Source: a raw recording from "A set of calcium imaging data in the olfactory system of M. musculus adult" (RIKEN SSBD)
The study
In vivo two-photon GCaMP imaging of the adult mouse olfactory system (sensory neuron cell bodies, their axon terminals in glomeruli, and mitral/tufted cells), comparing activity during nasal airflow and during odors at several dilutions.

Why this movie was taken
It is one recording of many, the increased-airflow trial; a companion file in the record shows amyl acetate 1:2000. It films olfactory bulb glomeruli; the labeled structures are inferred to be mitral/tufted cell dendrites. GCaMP variant and mouse line are not given. Artificial sniffing is inferred at one cycle per 0.6 s. The stimulus is an increase in nasal airflow, rates unknown; its time is not recorded, and onset near 43 s is only inferred from sampled trials of the series. Both panels show the same 441 x 24 µm strip (0.66 µm per pixel, enlarged 3x). Top: fluorescence in gray. Bottom: dF/F against the mean of 36-41 s, blurred by 4 µm: black no change, red, yellow, white increasing rises, blue and cyan decreases. 275 frames, 0.102 s apart, each the mean of 3 scans, cover 36.0-63.9 s of a 70 s recording. There is no motion or bleaching correction, so movement or drift can mimic signal.

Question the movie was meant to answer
Does calcium in the glomeruli change when nasal airflow is increased, and if so where, when and in which direction?

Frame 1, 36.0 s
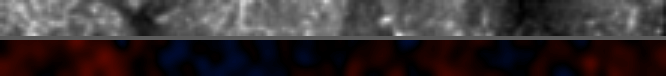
The tissue is the glomerular layer of the olfactory bulb, where the nose hands its signals to the brain. In mice, sensory neurons sharing one odorant receptor send their axons to the same few glomeruli and release glutamate onto the apical tufts of mitral and tufted cells, while local interneurons inhibit both sides of the synapse. GCaMP, here probably in those tufts, brightens when depolarization lets calcium in. Other work shows that many sensory neurons also respond to the mechanical force of airflow, so sniffing alone can drive a glomerulus. This trial asks whether stronger airflow raises or lowers calcium, and whether neighbouring glomeruli differ.

For now the network appears to be at baseline. Grainy neuropil, probably packed dendritic branches, forms broad territories likely to be several glomeruli, separated by darker gaps that may be interglomerular space or blood vessels. Small bright spots are perhaps thick dendrites or cell bodies. The dF/F map holds only faint, scattered rises and dips, with no territory strongly active. Because this moment belongs to the reference period, these patches probably reflect ongoing sniff-linked or spontaneous activity, noise or slight tissue movement; one frame cannot separate them.

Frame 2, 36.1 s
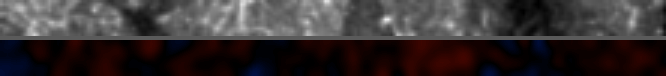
The glomeruli remain at baseline, with no territory showing a sustained calcium change over this tenth of a second. The weak dF/F patches have rearranged: the rise across the near-end territory has fallen from about 5% to 1%, with a dip now at that edge, while the central neuropil that held dips now shows faint rises, and a slightly stronger rise lies in the territory beyond the narrow dark gap.

Single small patches can still be photon noise, but the near-end fall is shared across a whole territory, and noise should largely average out over so many dendrites. A fall of a few percent in 0.1 s is also not too fast for calcium, because fast GCaMP variants halve their signal within roughly 0.1-0.3 s (PMC10060165). A small sniff-locked component is therefore possible, although the interval covers only about a sixth of the inferred 0.6 s cycle; it would have to recur in the same glomeruli at that rhythm. Slight tissue movement is not yet excluded.

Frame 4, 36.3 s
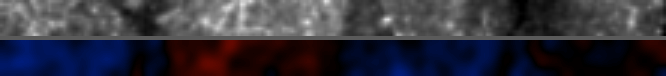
The glomerular territories are now diverging: calcium rises modestly throughout the large central territory while it falls in the neighbours on both sides. The central rise appeared first, within a tenth of a second, and persists in the next frame as the flanking dips deepen and spread. The territory that held the strongest weak rise at 36.1 s has reversed to a dip, and the far end stays mixed.

The changes largely stop at the darker gaps, as expected if each glomerulus follows its own receptor's input; noise would not respect these borders for two frames. The bright dendrites stay in place, arguing against sideways movement, though a slight focus shift remains possible.

This is probably ongoing sniff-linked activity at different phases. The dips need not mean inhibition: measured against an average across sniffs, calcium clearing between bursts of input also reads as a decrease. Recurrence near 0.6 s would support this.

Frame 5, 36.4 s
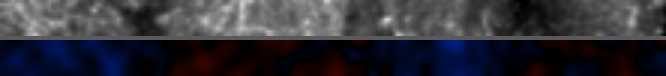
The glomerular pattern is relaxing toward baseline rather than building into a response. Calcium in the large central territory remains slightly raised, but the rise has weakened and broken into patches, and small dips now intrude on the side nearer the narrow dark gap. The flanking decreases behave differently: the one near the end of the strip is fading unevenly, while the one beyond the narrow gap persists and deepens locally.

A dip lasting several frames fits calcium clearing slowly after earlier input, or sustained inhibition, better than independent photon noise. The central rise fell from about 5% to 2% in a tenth of a second. That is quick, but fast GCaMP variants can come close to it, and the variant here is unknown. The territories still change as units, so the borders seen at 36.3 s remain the better guide than noise, although a small focus shift could contribute. Less than one inferred sniff cycle has passed, so rhythm remains untested.

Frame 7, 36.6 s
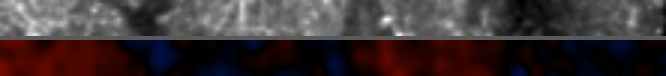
The two glomerular territories flanking the large central one have switched together from a calcium dip to a modest rise, probably because a new sniff has driven their dendrites. Both returned to or slightly above baseline within one frame, then strengthened and filled in by 36.6 s. The central territory lost its rise and is now a patchwork of weak rises and dips, and the far end stays mixed.

This direction suits GCaMP better than the central fade did, since the indicator brightens quickly when calcium enters and dims slowly. The quick reversal also makes sustained inhibition, which I allowed for at 36.4 s, a less likely cause of the dips than clearance between bursts of input. The territory beyond the narrow gap last rose around 36.1 s, so about half a second separates its rises, a first hint of the inferred 0.6 s rhythm. One interval cannot establish it, and because the changes are small, a focus shift could still contribute.

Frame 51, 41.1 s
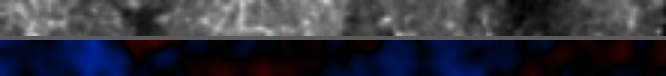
The glomeruli are still cycling around baseline, with no lasting gain or loss of calcium over these four and a half seconds. The two flanking territories, raised at 36.6 s, are now in a dip. They were also low near 40.5 s and mildly raised around 40.7-40.9 s, so one trough follows another after about 0.6 s. The rhythm holds throughout, at 0.60 s per cycle, and swings calcium by about 5% either side of its mean in both flanks. It is shared across each territory, so the dips are better read as its low phase than as new inhibition.

The central territory keeps the same rhythm more weakly, peaking about 0.2 s after its flanks rather than exactly opposite them. In other work, mitral and tufted cells lock to different phases of the sniff even without odor (PMC7378796), so the lag probably reflects different input or cell types.

The bright spot beside the narrow gap, perhaps a cell body or thick dendrite, looks compact when its territory rises and dimmer and more oblique when it dips. It stays in place to within about 0.1 µm, and brightening alone accounts for nearly all of its change, so sideways movement adds little; a small focus shift cannot be excluded. No airflow response is evident yet.

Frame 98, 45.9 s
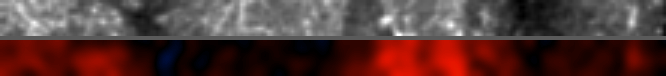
The airflow response has begun and is already waning. Beyond the narrow gap, dendritic calcium jumped at 43.0 s, reached about 65% above baseline within 0.3 s and again near 43.9 s, then declined to about 28% over the sniff cycle ending here. The near-end territory joined within 0.1-0.2 s but swung more, from a few percent to peaks near 28%. The far end also rose, by about 16% at first and 5% now. Each sniff therefore adds calcium before the last load has cleared, and beyond the gap the sniff-locked swings have roughly doubled.

Odorant receptors make many sensory neurons sensitive to airflow pressure, and in other work about half of glomeruli respond to airflow, to differing degrees (PMC13116878). Stronger flow could also carry more background odor. The large central territory, though it lies between two responders, stays within about 3% of baseline averaged over sniffs, so the effect is selective. Its brief dips in this cycle are no larger than its earlier rhythm and need no inhibition.

Movement cannot explain the rise: it fills whole territories while the bright dendrites stay in place and the centre is unchanged. The decline under probably constant airflow suggests sensory adaptation or growing interneuron inhibition.

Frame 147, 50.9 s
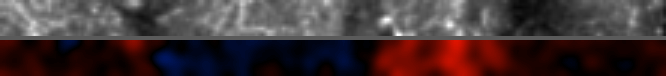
The airflow response has weakened everywhere but persists most clearly in the glomerulus beyond the narrow gap. Calcium in its dendrites averages about 17% above baseline over the sniff cycle ending here, down from 28% five seconds earlier, with a peak near 50.5 s and a floor that stays raised. The near-end territory peaks with it and touches baseline or slightly below at 50.7-50.8 s. Its pre-stimulus troughs lay 5-9% below baseline, however, so its whole cycle is still lifted, by about 6% on average. The far end keeps only about 3%.

The sustained part wanes faster than the rhythm: beyond the gap the sniff-locked swings are still near 8% either side of the mean, against about 5% before the stimulus. Each sniff thus continues to drive these glomeruli strongly while the standing calcium load shrinks, through sensory adaptation or interneuron inhibition. Airflow may instead have dropped somewhat, as its offset is unknown. Rise and fall within a sniff each take about 0.3 s, which a fast GCaMP can follow, and the dendrites hardly move with the rhythm.

The central territory still gains nothing. A compact dip at its edge persists through the cycle but is no larger than that spot's fluctuations before the stimulus.

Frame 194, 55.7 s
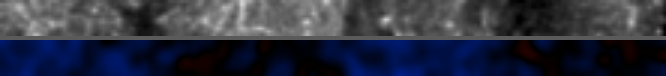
The airflow response held on and has now ended abruptly in the glomerulus beyond the narrow gap. From 51 to 55 s its calcium stayed about 8-12% above baseline averaged over sniffs, with peaks of 17-25%. It then rose only modestly near 55.1 s, crossed baseline between 55.4 and 55.5 s and now sits below it. The near-end territory fell at the same time, from a few percent above to about 8% below. A drop this sudden, shared by both after several steady seconds, points to airflow returning to its earlier rate more than to continued adaptation.

Within the central territory one curved process, probably a single dendrite, brightened locally by about 30% at 54.5-55.0 s while a neighbouring process and the rest of the territory did not. This looks like a calcium event in one branch, independent of the glomerulus-wide rhythm, though a local focus change is possible.

The central territory as a whole shows no airflow-linked change: its rise at 55.3-55.6 s, in streaks along bright processes, is the usual late peak of its own sniff cycle, somewhat larger than most. The compact dip at its edge outlasts the response, so airflow-evoked inhibition is an unlikely cause.

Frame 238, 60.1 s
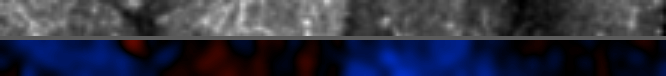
The glomerulus beyond the narrow gap has gone from losing its airflow response to undershooting its pre-stimulus level. Its calcium was lowest around 56.6-57.8 s, about 14% below baseline averaged over sniffs, and is still about 11% below in the cycle ending here, deepest around 59.6-59.8 s and shallower near 60.0 s. The near-end territory has also dropped, by about 7-9%. It approaches baseline only at the peaks of its cycle, so its mean is lowered too.

The sniff-locked swings beyond the gap have shrunk to about half their pre-stimulus size. Less calcium per sniff together with a lower mean suggests reduced drive after strong activity, perhaps from adapted sensory neurons, or lingering interneuron inhibition. In other work, reduced glomerular responses after prolonged odor trace mainly to the sensory neurons (PMC4585128).

Uniform bleaching is a poor sole explanation, because the central territory holds its level and still peaks at 59.6 s. A small focus shift when airflow changed remains possible, since fine detail in the central territory altered slightly at that time. The compact rise beside the other dark gap also came and went during the response, so it is no evidence of slow drift.

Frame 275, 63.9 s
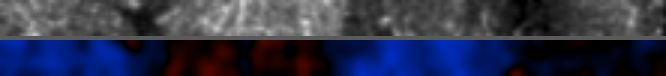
The two glomeruli that responded most to airflow now both sit below their pre-stimulus level while still cycling. Calcium averages about 10% below baseline beyond the narrow gap and 11% below at the near end over the sniff cycle ending here, shallowest near 63.5-63.6 s and deep again by 63.9 s. The first has partly recovered from its minimum near 57 s, and its sniff-locked swings have begun to grow again, whereas the near end has sunk slowly. The equal depth, despite a weaker response at the near end, undercuts the link between response strength and later loss.

Persistent sniff-linked input on a lowered floor could reflect adapted sensory neurons or lingering inhibition. Slow focus drift or uneven bleaching probably adds to the near end's gradual fall. The central territory has kept its level, and its rhythm still peaks about 0.2 s after the flanks, a fixed lag between glomeruli rather than evidence of movement.

Overall, the trial supports a selective, transient calcium increase, strongest beyond the narrow gap, weaker at the near and far ends; it does not establish airflow-evoked inhibition.

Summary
Olfactory bulb glomeruli pass nasal input to mitral and tufted cells, whose dendrites probably carry this GCaMP signal. From 36 to 43 s, calcium cycled weakly around baseline every 0.60 s, the inferred sniff interval. Both flanking territories cycled together and the central one about 0.2 s later. The tissue moved sideways by no more than about 0.1 µm with the rhythm, so most of it is probably calcium. At 43.0 s calcium jumped beyond the narrow gap, reaching about 65% above baseline within 0.3 s, and stayed near its highest until 44.5 s. It then waned with a time constant of roughly 3 s to a plateau near 10%, probably through sensory adaptation or interneuron inhibition, while strong sniff-linked peaks continued. Between 55.0 and 55.5 s it fell abruptly below baseline, as expected if airflow returned to its earlier rate. The undershoot was deepest around 56.6-57.8 s, about 14%, and had only partly recovered by 63.9 s. The near-end and far-end territories rose less, to about 28% and 16%, and the large central territory never clearly responded.

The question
The movie answers this largely. Glomerular calcium does change: it rises selectively, most strongly beyond the narrow gap, more weakly at the near end and least at the far end, while the central territory gains nothing. The rise begins at 43.0 s and ends near 55.5 s. In the companion amyl acetate trial of the same strip, signals rise and fall at nearly the same times, but the far end responds most and the near end barely; the central territory is again silent. The airflow pattern is therefore not a general change in brightness. The later decrease is real in the record, but whether it is inhibition is not settled, because airflow times are inferred, focus and bleaching are uncorrected, and this is a single airflow trial.

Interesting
1. Neighbouring glomeruli differ in airflow sensitivity, and their ranking for airflow differs from that for amyl acetate. Their receptors may differ in mechanical sensitivity or in response to background odor. I am confident of the difference, not its cause. Repeat with filtered air, and in mice lacking the olfactory cAMP channel.

2. Calcium undershoots after the response ends, with sniff-locked swings beyond the gap at about half their earlier size. That glomerulus returns only to about baseline at first after the odor and later sits about 4% below, so the deep undershoot follows airflow. The near end sinks slowly in both trials, so part of its fall is probably drift or bleaching. I am moderately confident of adapted sensory neurons or lasting inhibition, though an airflow-linked focus shift could contribute. Image a calcium-insensitive marker, vary airflow duration, and block GABA receptors.

3. The sustained rise wanes while sniff-linked peaks persist, still larger than before the stimulus. The circuit may damp steady drive yet preserve sniff timing, which would keep room for odor signals. My confidence is moderate for the pattern, low for its purpose. Record sniff pressure, compare sensory axon terminals with mitral and tufted dendrites, and vary sniff rate.

